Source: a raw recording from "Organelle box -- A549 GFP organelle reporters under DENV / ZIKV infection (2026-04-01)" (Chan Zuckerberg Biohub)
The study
Live A549 human lung adenocarcinoma cells, each well carrying one GFP-tagged organelle marker (SEC61B, TOMM20, EEA1 or CLTA), were filmed in 3D by spinning-disk confocal every 6 h in uninfected, Dengue-virus and Zika-virus wells, two wells per condition.

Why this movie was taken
It is one field of many in a systematic collection, not chosen for what it shows, and may be uneventful. Well C6, Zika virus added; with this marker there are 17 Zika fields (C5, C6), 17 Dengue and 16 uninfected. Left: GFP-tagged EEA1, a marker for early endosomes, as a maximum projection that may not span the full cell depth (gamma 0.7; brightest parts can saturate). Right: label-free phase, one plane. Scale 0.352 µm per pixel. Four frames, 0, 6, 12 and 18 h after the first; filming began a few hours after virus was added, dose not given. No channel reports which cells are infected. Cells can move, divide or detach unseen between frames. Bleaching, drift and focus are uncorrected; fields of one well may overlap and are not independent replicates.

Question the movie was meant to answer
Do the EEA1 signal, cell shape or cell coverage change over 18 h in a well given Zika virus, and if so how, compared with the uninfected and Dengue wells?

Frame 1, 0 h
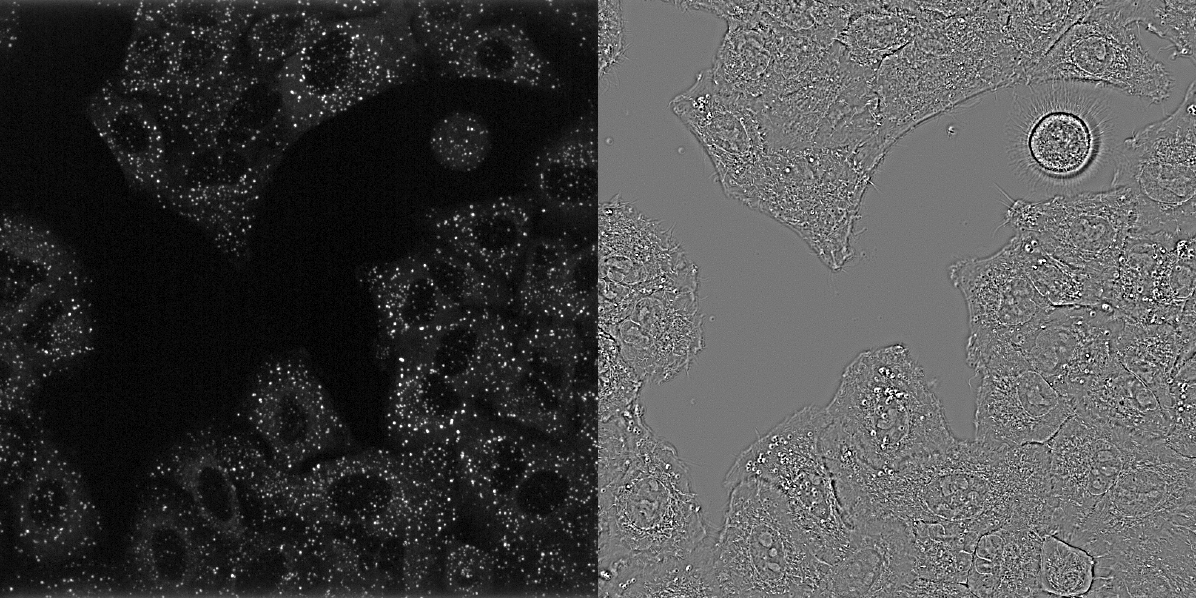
These A549 cells are epithelial cells sorting what they have just internalised. EEA1 is a tether: it binds Rab5-GTP and the lipid PI3P on early endosomes and helps them capture one another and fuse, before cargo is recycled or sent on to lysosomes. In other work, Zika enters by clathrin-mediated endocytosis, meets EEA1 endosomes within about 10 minutes and fuses in late endosomes [PMC6500006], then replicates on remodelled ER. With virus added hours ago, much of the first entry has probably already happened, so the film mainly tests whether later infection alters endosomes, adhesion or survival.

At this point the endosome system looks ordinary. Adherent cells hold many separate EEA1 puncta spread through the cytoplasm over a faint diffuse pool, probably unbound EEA1, and nuclei stand out as dark ovals. Nearly all puncta are too small to show a ring or lumen here. One cell on the upper edge has brighter puncta and a brighter diffuse pool than its neighbours, which may simply be variable expression. The cells form flat, cohesive sheets around a cell-free gap of about a quarter of the field, with pointed or ruffled free edges. One rounded cell in the gap, about 22 µm across, has puncta throughout and no dark nucleus, so it is probably in mitosis, although a detaching cell is possible. Several cells contain coarse phase-dense vesicles, but nothing here identifies infection.

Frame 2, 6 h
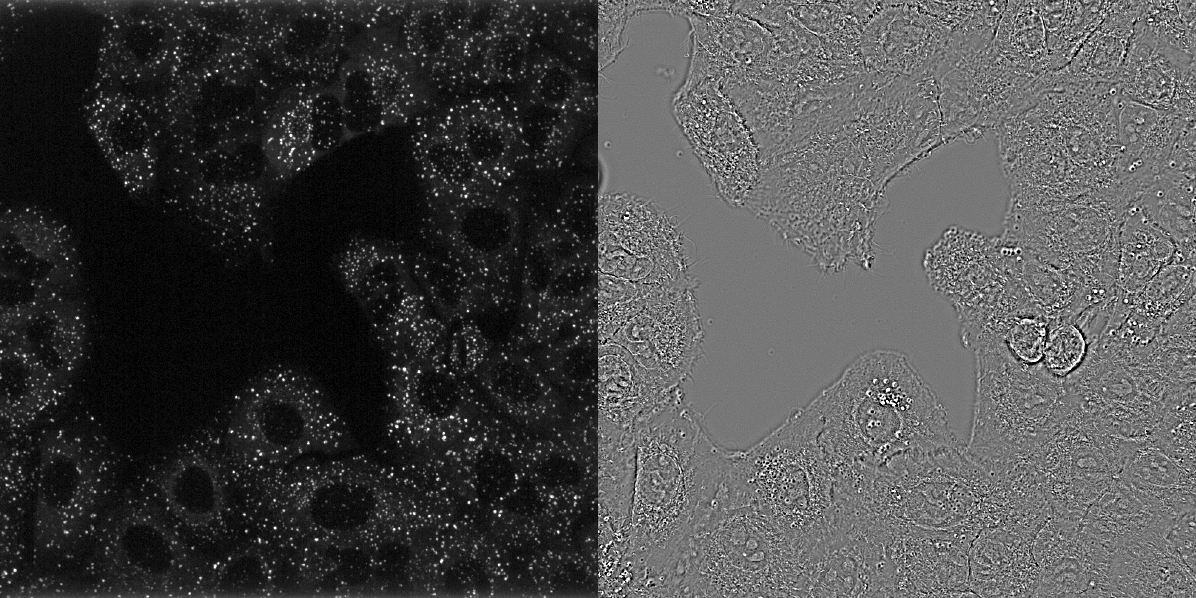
The epithelial sheets are closing the gap by spreading and probably by dividing, cutting the open area from about 25% to 18% of the field. They close it mostly at its narrow ends: flat cells now join the upper and right-hand sheets across the inlet that held the rounded cell, and the left and lower sheets have met across the cleft at the lower left. Two neighbouring nuclei lie about where the rounded cell sat, which fits mitosis followed by flattening of the daughters, but six unseen hours leave detachment or replacement by migrating neighbours possible.

On the upper edge, the single brightest cell of 0 h is replaced by two bright cells sharing a border, each with EEA1 puncta gathered on the side of its nucleus away from the other. They are probably its daughters, with endosomes grouped around each microtubule-organising centre. Within the right-hand sheet, two rounded cells touch. One has EEA1 puncta on both sides of a narrow dark bar, probably condensed chromatin excluding endosomes, so this is likely a late division; a metaphase cell beside another rounded cell would look similar.

Elsewhere early endosomes remain numerous, separate puncta, without field-wide clumping or loss of EEA1 to the diffuse pool. Nothing here points to a Zika effect, though infected cells cannot be identified.

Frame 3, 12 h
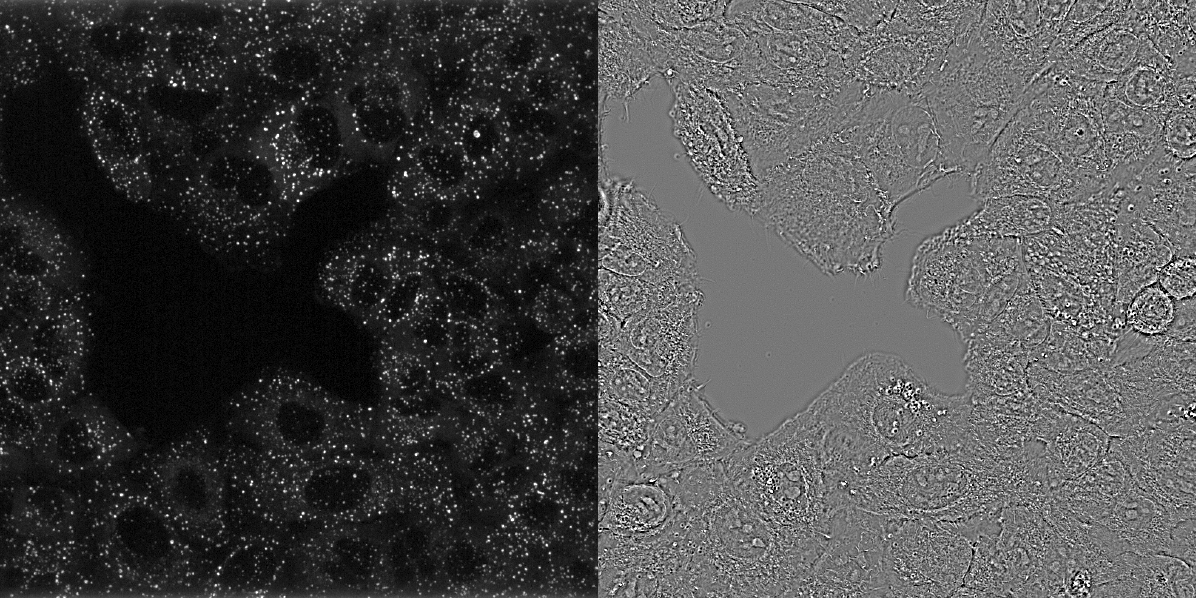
The A549 sheets keep advancing into the gap, now about 13% of the field, so their cells still adhere, spread and probably divide. The upper-left channel has been cut short as its banks met, the upper-right inlet has narrowed, the tip of the lower-right bay has begun to fill, and the compact cluster on the right edge is flatter, with two nuclei side by side near its tip. The touching rounded pair has been replaced by flat cells, which supports division, though detachment or migration could leave the same picture.

Two rounded cells now touch farther right. The fully visible one has EEA1 puncta around a darker, EEA1-poor centre, which could be condensed chromatin or a re-formed nucleus, so its stage is uncertain.

EEA1 remains mostly on dispersed, separate early endosomes. The two bright cells on the upper edge keep puncta grouped beside their nuclei. One cell in the upper right sheet has an unusually large EEA1 structure about 2.2 µm across, with a dimmer centre on one side; it lies over the nucleus and coincides with a phase-dark inclusion, possibly a swollen or fused endosome or macropinosome. As a single example, it is not evidence of a Zika effect. Cell coverage has risen. One small coarse phase-dense clump at the lower right could be debris or a cell remnant; no other sign of death is obvious.

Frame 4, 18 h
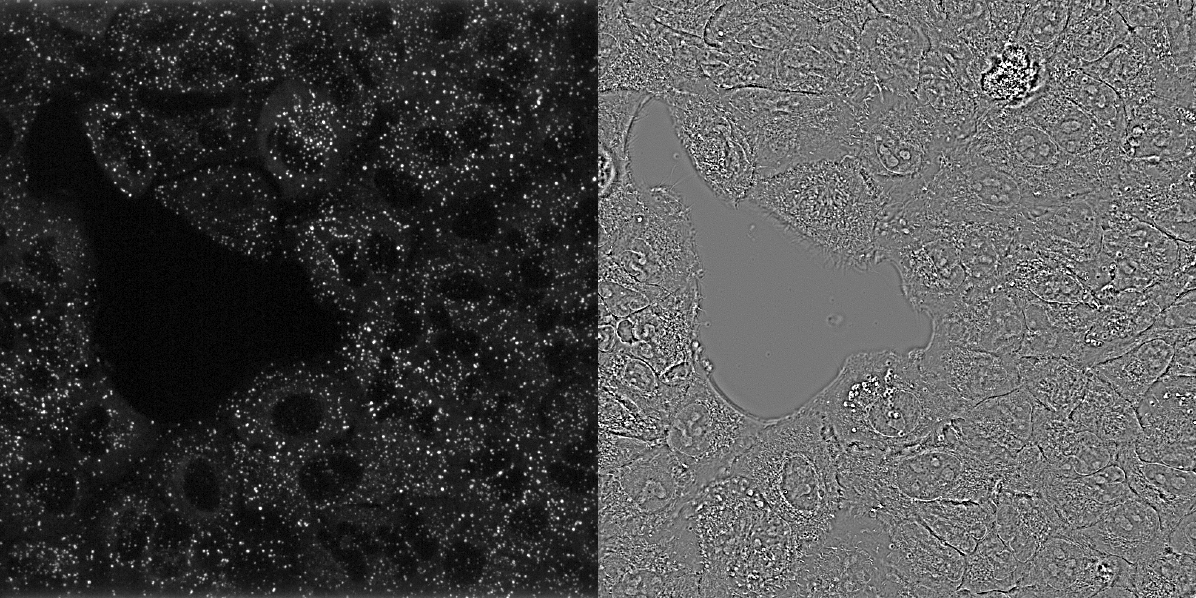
The A549 sheets keep closing the gap, now about 9% of the field, by filling its corners rather than advancing evenly. The inlet between the upper and right-hand sheets has disappeared as their cells met, the lower-right bay has filled further, and cells have also advanced at the upper-left and lower-left corners. The middle of the left edge has barely moved, and the pointed cell that led the upper sheet has drawn back a few micrometres into a compact, granular oval. It may be contracting its front, being pulled back by neighbours or preparing to round up. The far-right rounded pair is replaced by flat cells, again consistent with division, though unproven.

One coarse, phase-dense, lumpy body now sits on the upper right sheet. It is probably a dying cell or its remains, with no matching strong EEA1 signal, perhaps because it lies above the projection. One such body cannot be tied to Zika.

Early endosomes stay numerous and separate. One upper cell has a bright diffuse EEA1 pool, no stronger than in the bright upper-edge cells at 12 h, and puncta gathered beside its nucleus, probably near the microtubule-organising centre. It is probably one of that bright pair; the other cannot be followed. The large EEA1 structure is no longer evident, so it was probably transient or moved. Overall coverage rose over 18 h without field-wide EEA1 redistribution.

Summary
EEA1 on early endosomes helps newly internalised vesicles dock and fuse before cargo is recycled or sent to lysosomes. Throughout the movie the A549 cells kept this system as many separate puncta over a weak diffuse pool. At 0 h they formed cohesive sheets around a gap covering about 25% of the field; it fell to 18%, 13% and 9% at 6, 12 and 18 h. Cells sealed the right-hand inlet and the lower-left cleft by 6 h, shortened the upper-left channel and narrowed the upper-right inlet by 12 h, and merged the upper and right-hand sheets by 18 h, while the tip of the upper sheet drew back slightly. Spreading, migration and probably division contributed. The rounded cell at 0 h and the rounded pairs at 6 and 12 h were each replaced by flat cells in the next frame, which fits mitosis without proving it. A large EEA1 structure about 2.2 µm across appeared only at 12 h, and one large, coarse, probably dying body only at 18 h.

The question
The movie answers the question partly. Cell coverage clearly rose, and most cells stayed flat and adherent, with one probable dying cell or large remnant at 18 h and a small coarse clump at 12 h. EEA1 stayed punctate and dispersed. Over covered areas, puncta density rose about 20% and mean EEA1 signal about 11%, which crowding, cell thickness or focus could explain. A few other fields give a limited comparison: gaps also shrank in two uninfected fields (39 to 12% and 53 to 28%), two Dengue fields (22 to 4% and 28 to 12%) and another Zika field of this well (20 to 5%). Puncta density changed by +12 and +5% in the uninfected fields, -17 and -2% in the Dengue fields and +11% in the other Zika field. With so few fields these differences are no evidence of a Zika effect, and none stands out. In other work, A549 cells given Zika at one infectious unit per cell began rounding only around 24 h after infection [PMC9431523], so this film may end too early to show damage. No infected cell can be identified, so a Zika effect is neither shown nor excluded.

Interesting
1. The brightest cell on the upper gap edge at 0 h is replaced by 6 h by two bright cells with EEA1 puncta in mirror-image clusters beside their nuclei, which persist at 12 h; one bright clustered cell remains at 18 h. They are probably daughters, with endosomes drawn toward the microtubule-organising centre by dynein. A cell in an uninfected field clusters puncta similarly, so infection is not needed. I am fairly sure of the clustering, moderately of the division, and unsure which cell remains. Frequent imaging, viral E-protein staining and dynein inhibition would test it.

2. A cell at the lower gap edge keeps coarse phase-dense vesicles near its nucleus in all frames, without matching large EEA1 structures. They are probably lysosomes, lipid droplets or lamellar bodies, since A549 cells resemble alveolar type II cells. Confidence is moderate, because the projection may miss them. LysoTracker, BODIPY and ABCA3 labelling would distinguish them.

3. The gap closes mainly at its narrow corners, on the left as well as the right, while the middle of the left edge and the upper tip barely gain; the lower-left margin is a smooth arc at 18 h. In other epithelia, concave edges close by purse-string-like contraction and convex edges by crawling [PMC12527913], so actomyosin cables could be pulling the corners shut. Confidence is low, since actin is not labelled. Live actin and myosin imaging with myosin inhibition would test it.

